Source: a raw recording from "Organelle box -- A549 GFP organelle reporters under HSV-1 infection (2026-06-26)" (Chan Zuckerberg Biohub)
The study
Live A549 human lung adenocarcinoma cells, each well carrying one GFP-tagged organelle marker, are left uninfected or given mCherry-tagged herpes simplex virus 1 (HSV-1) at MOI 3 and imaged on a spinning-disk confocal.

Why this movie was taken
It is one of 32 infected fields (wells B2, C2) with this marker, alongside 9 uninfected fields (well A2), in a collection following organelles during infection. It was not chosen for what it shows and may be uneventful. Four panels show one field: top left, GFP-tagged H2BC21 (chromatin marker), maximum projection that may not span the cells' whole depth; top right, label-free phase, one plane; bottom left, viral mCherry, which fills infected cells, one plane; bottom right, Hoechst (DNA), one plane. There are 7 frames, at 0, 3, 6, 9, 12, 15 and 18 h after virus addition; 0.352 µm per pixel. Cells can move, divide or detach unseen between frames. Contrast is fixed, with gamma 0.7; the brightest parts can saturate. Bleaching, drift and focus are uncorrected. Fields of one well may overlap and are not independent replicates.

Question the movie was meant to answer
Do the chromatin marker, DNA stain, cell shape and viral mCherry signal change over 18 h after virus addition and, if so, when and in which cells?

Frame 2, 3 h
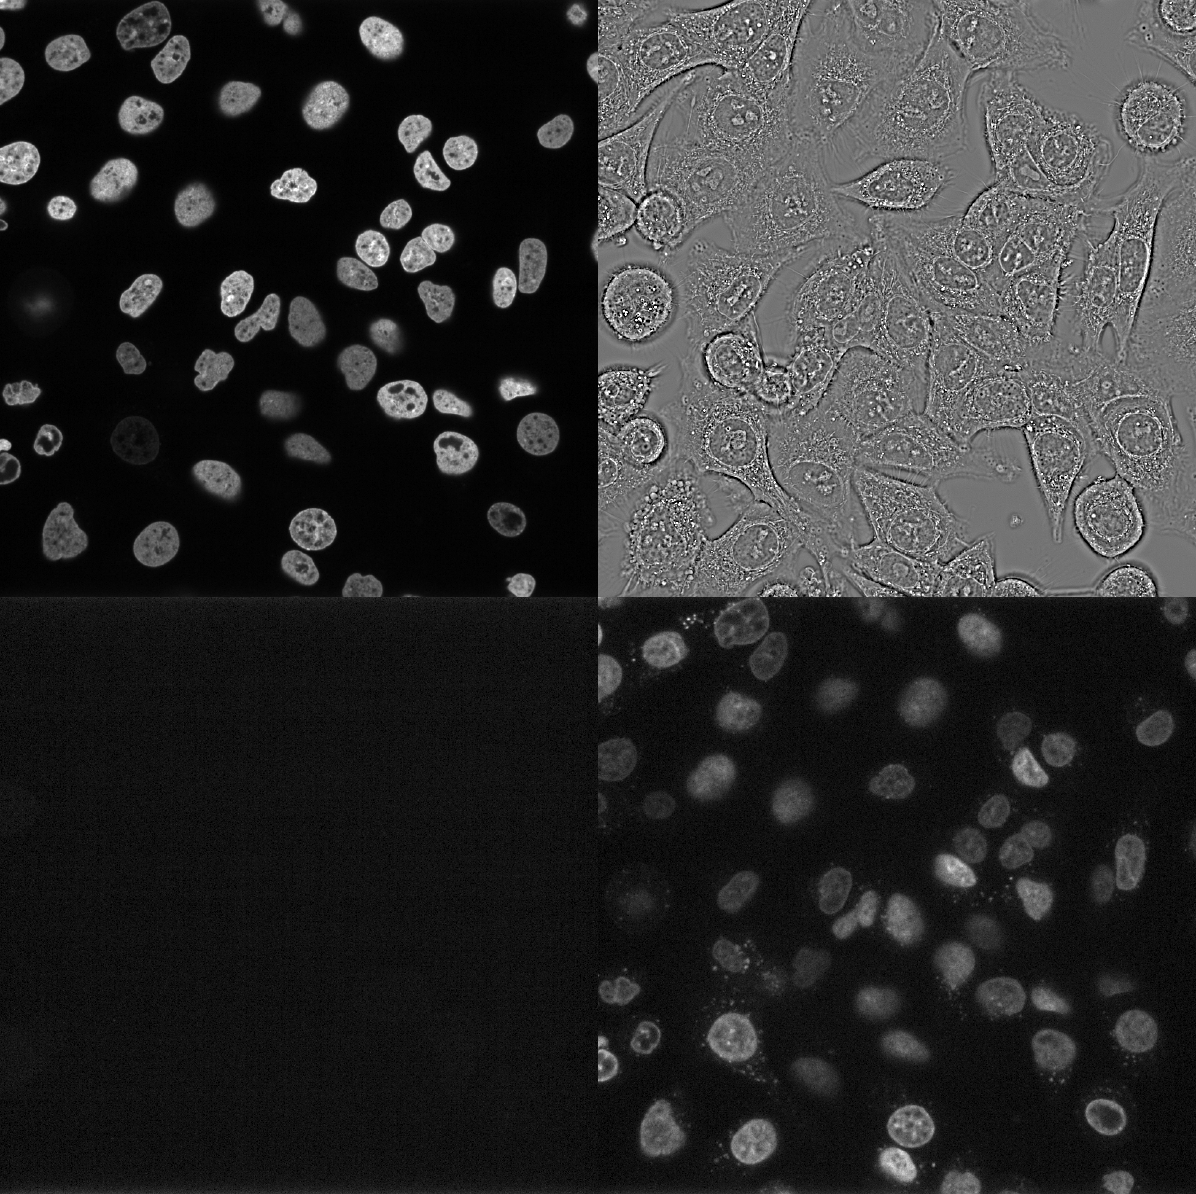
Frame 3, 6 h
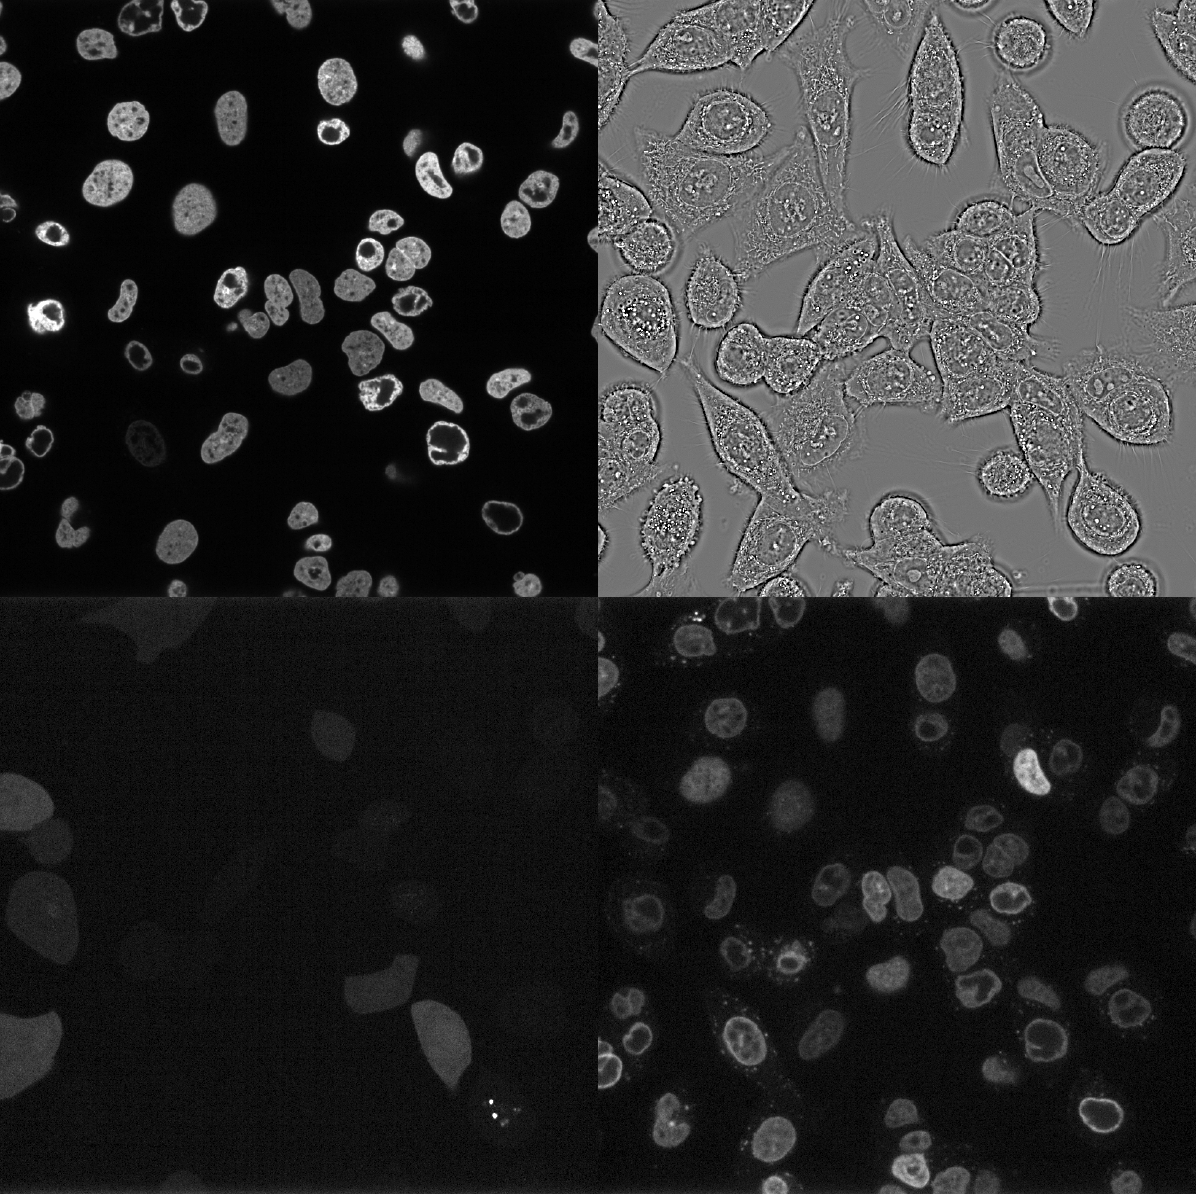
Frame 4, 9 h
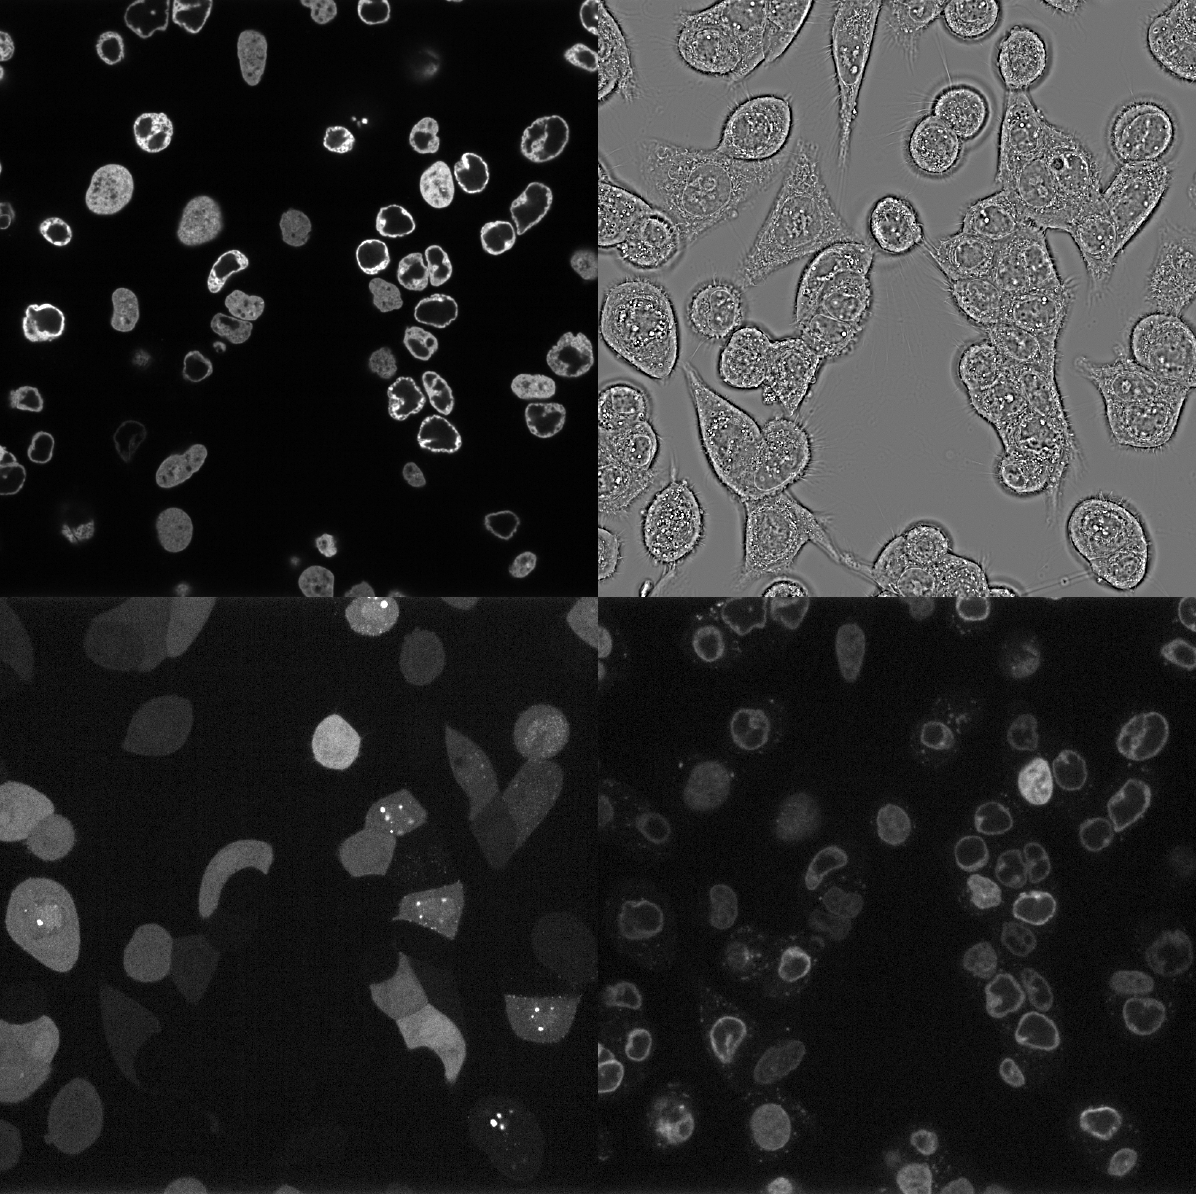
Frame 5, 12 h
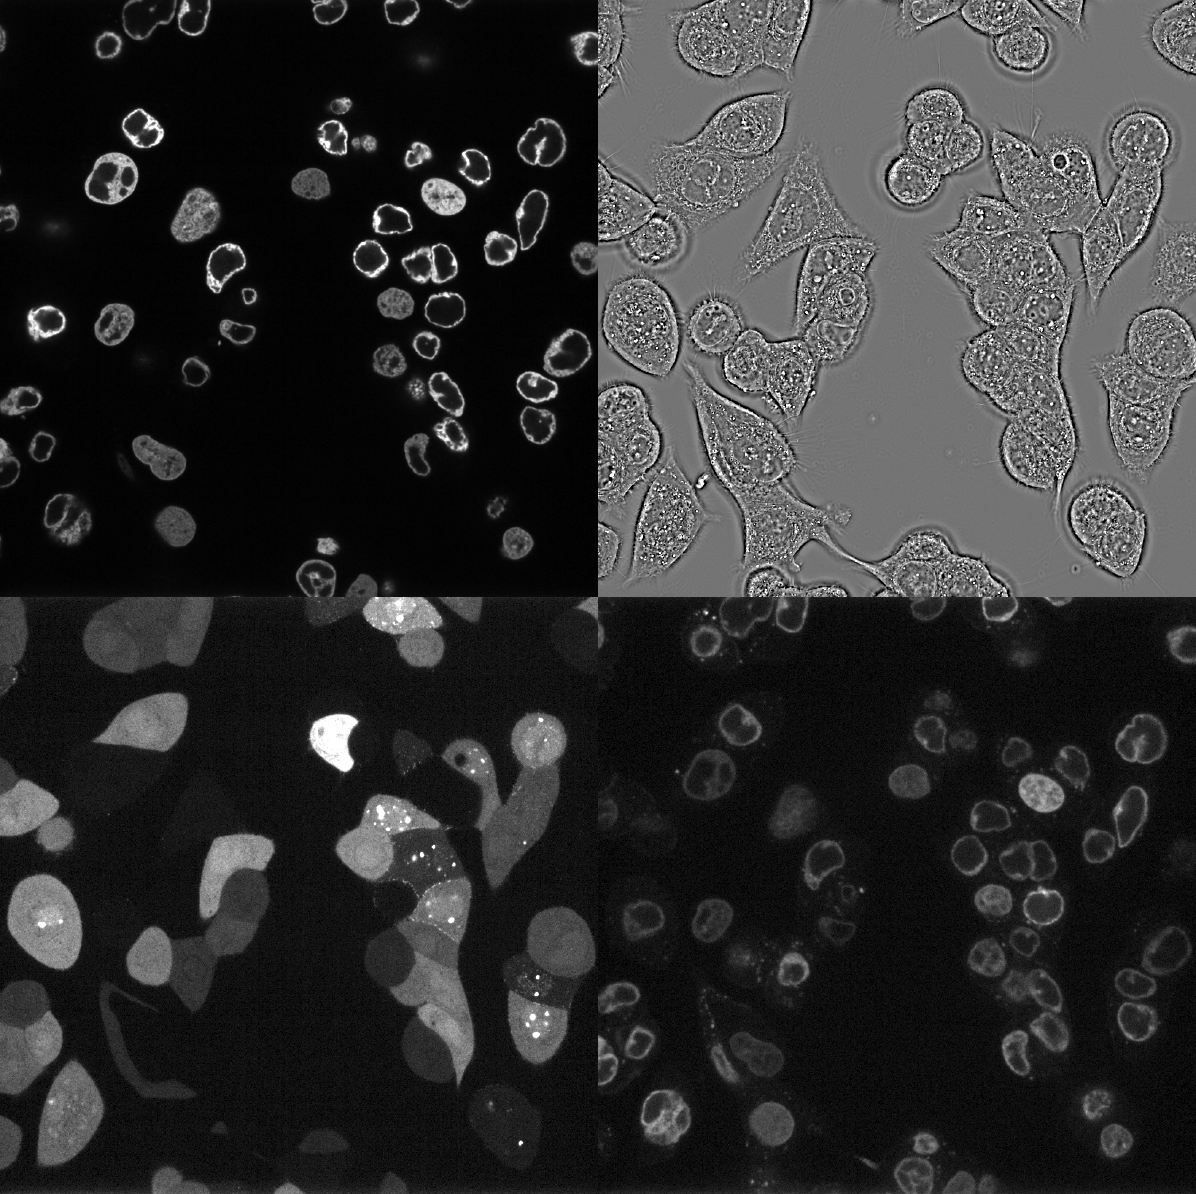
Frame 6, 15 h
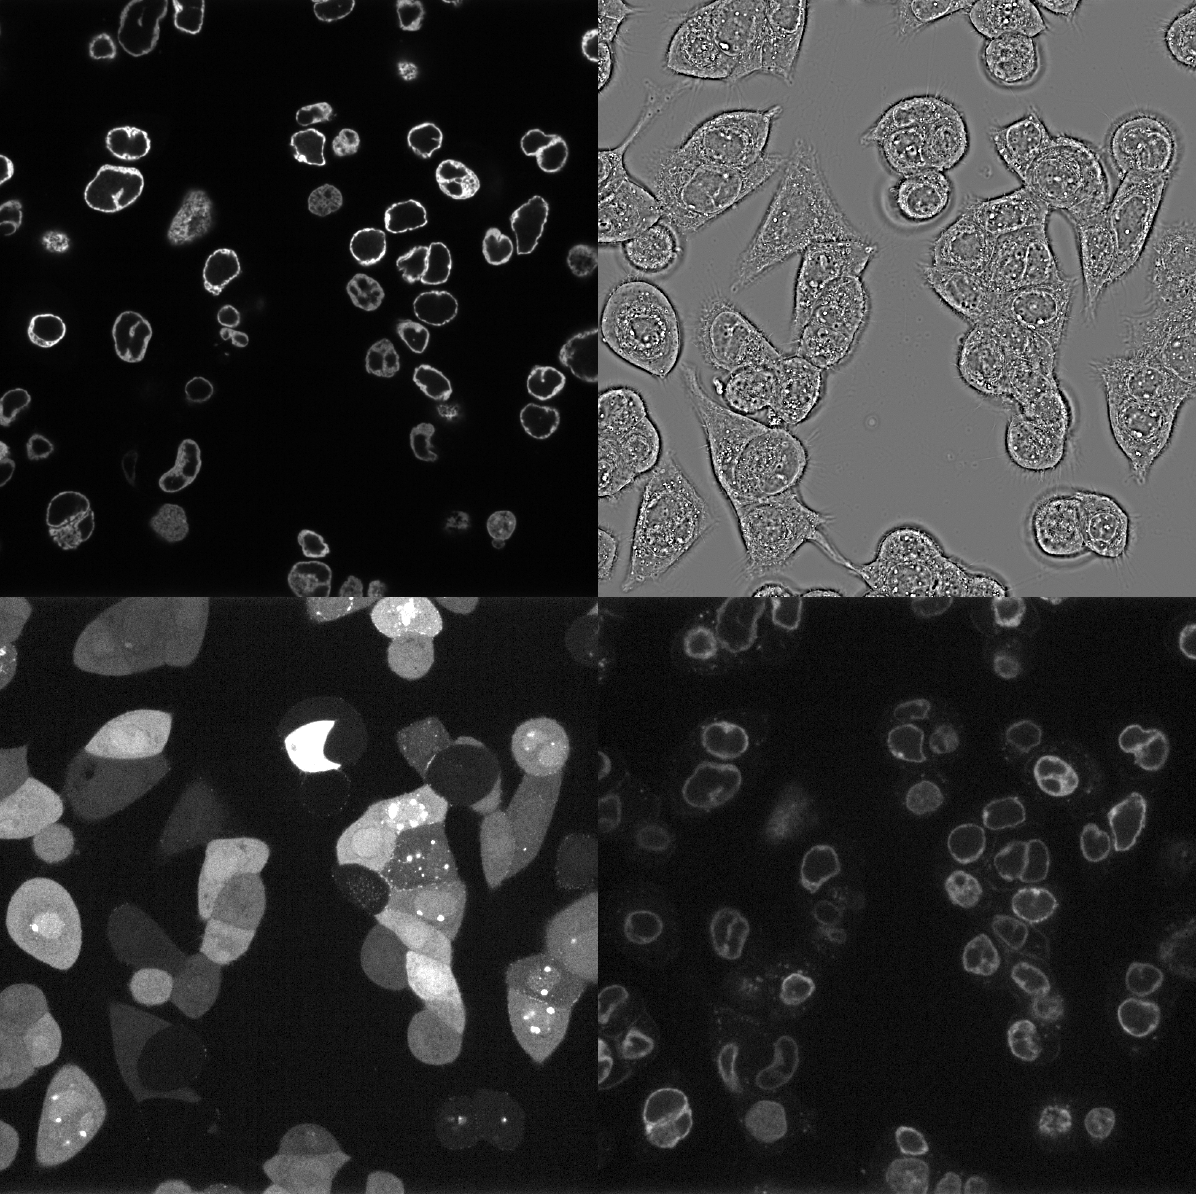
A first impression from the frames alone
One of the earliest cells to hollow its nucleus stays among the dimmest for diffuse mCherry through 18 h and shows mainly puncta. Seen: this nucleus is rim-like at 3 h and almost empty at 6 h. The cell shows bright puncta at 6 h, but its diffuse mCherry stays weak while later-responding cells become far brighter. This differs from laggards whose mCherry rises after their nuclei open, because here the lag never resolves. Inference: infection may have stalled after genome replication, host translation may have shut down, the reporter may be lost or sequestered in puncta, or the cell was already compromised and its hollow nucleus is not viral.

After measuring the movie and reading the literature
Early-hollowed nucleus, but viral reporter stays dim
Of eleven cells followed whose nuclei were already opening 3 h after herpes virus was added, two never filled with the virus's red reporter; the one first noticed made a few bright red dots inside its nucleus by 6 h and stayed roughly ten times dimmer than most of the others while its nucleus fell apart.

What cannot be tested comes first: no viral protein, caspase or viability stain exists here, so neither the stage at which this infection stalled nor cell death is established.

The reader's observation is real. An isolated cell can be followed through all seven frames. At 3 h its nucleus is the most hollow in the field. At 6 h chromatin is a thin ring with several mCherry puncta inside. Diffuse mCherry rises only to about 8 units and flattens from 9-12 h.

How unusual is this? I followed by eye 11 cells whose nuclei were open or opening at 3 h across four infected fields. Nine became bright and 2 of 11 stayed dim: this cell and one in well B2. The second reached about 15, shrank its nucleus by 6 h and had no nuclear puncta. Over 73 tracks, earlier opening usually means a brighter end (Spearman -0.38). Two dissimilar cells are outliers, not a class.

The stills hid two things. The rounded doublet is two cells, and the partner, with filled chromatin, owns the bright punctum at 12-18 h. The target's nucleus meanwhile shrinks, clumps and fragments. Its GFP sum falls 93%, although the partner's falls 48%, so bleaching, focus or turnover contributes.

It was tempting to blame the dimness on this collapse. The measurements went against that: one bright early cell lost its visible GFP nucleus by 18 h, and another shrank to 57% of its starting area while losing 79% of its GFP. Collapse accompanies the dimness here but does not explain it. Puncta do not explain it either, since other early cells with nuclear puncta filled brightly.

Infection is the likely trigger. Puncta never appear in two uninfected fields, and sustained empty rings were not seen there. Projection or focus could distort GFP totals, but not plausibly a ten-fold mCherry difference, because the plane cuts through the nucleus and neighbours in it are bright.

I give about 50% to an early infection whose reporter accumulation stopped, and about 25% to a cell already compromised. Viral genome replication is inferred from shape only.

The record has no paper and does not identify the mCherry construct. The nearest work I opened, PMC12153267, sorted HeLa cells with much replicated viral DNA but little late protein and hardly any infectious virus. Abortive cells are well described. What remains, after a limited search, is the live order of events in one cell plus one partial repeat: a new case of a known kind, of modest interest.

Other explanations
1. Cell compromised early, with ring-type apoptotic or other condensation (about 25%). For: rounded by 3 h; ring, clumps, fragments. Against: viral puncta at 6 h show some viral expression; similar-looking nuclei at 3 h brightened. Cannot be separated from the best explanation without markers.
2. Weak or damaged reporter in an otherwise normal infection (about 12%). Untestable here; the disintegration is unexplained, though collapse also occurs in bright cells.
3. Reporter sequestered in puncta (about 7%). Against: puncta fade with no diffuse rise; puncta also occur in early-hollow cells that filled (B_2_1 d, e; B_2_7 i), and other puncta-first cells fill one frame later. Saturation prevents a total.
4. Identity swap, focus or display artefact (<5%): isolated track, agreement of three channels, sharp Hoechst rim at 3-9 h, bright neighbours in the same mCherry plane.
5. Sharing of mCherry with the partner by fusion: levels are near equal from 12 h (7.8/7.2, 8.1/8.1, 7.7/8.4), but a border is visible at 15-18 h and signal was already low before contact. Not shown.

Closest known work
Nearest: PMC12153267 (passages read). HeLa, MOI 5, sorted by late Venus-Us11: genome copies rise 57.8-fold from f1 to f3, yet f1-f3 make hardly any infectious virus. Same: replicated viral DNA with little late protein in a subpopulation. Differs: sorted endpoints, no time order or nuclear shape; our reporter's gene class and viral DNA are unknown. Left as new: only the live order of events in one cell (very early hollowing, low plateau, nuclear disintegration) plus one partial repeat.
PMC6570482 (passages): live ICP4-YFP variability and abortive infection; its aborted ICP4-positive cells stop before replication compartments.
PMC10374626 (passages): low-expressing abortive cells in fixed images.
PMC6832731 (passages): chromatin marginalisation with compartment growth and nuclear enlargement; ours shrinks.
PMC3432071 (passages): tagged VP26 forms nuclear aggregates; a lead only, construct unknown.
PMC10317221 (passages): virus lacking VP22 replicates DNA with poor late translation.
PMC7948757 (passages): staged reporter virus.
PMC3185536 (abstract only): premature apoptosis in HSV infection.

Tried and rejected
Separate-group test: 92 full tracks in 4 infected fields, 73 with sustained hollowing; earlier opening goes with higher final mCherry (Spearman -0.38, p 0.001; cells are not independent). Full tracks opening at 3 h ended at 12.7-116 (n 5), at 6 h at 36.9-239 (n 18). No gap proves a separate group. The target was measured by hand.
Collapse as the cause of dimness: tested on the 11 early cells and not supported. GFP 18 h/0 h was 0.07 in the target and 0.39 in the second dim cell, but 0.03 in bright cell f and 0.21 in bright cell b (the others 0.11-0.65). Caveat: f's final position is approximate; h lies at the frame edge; e at 6 h and c at 0 h were mis-centred.
Puncta as the cause of dimness: rejected as a rule.
Late dim hollow cells (C_2_9 (201,466), B_2_7 (165,33), C_2_9 (87,451), B_2_1 (296,483)) opened at about 9-15 h and are not repeats. B_2_7 (550,508) lost identity and was excluded.
Processing: GFP is a maximum projection that may miss depth, and mCherry and Hoechst are single planes; this could alter GFP totals, not plausibly make a ten-fold mCherry difference across a cell sectioned through its nucleus. Gamma was inverted; saturation affects puncta only. Nothing was averaged in time, but 3 h gaps hide onset.

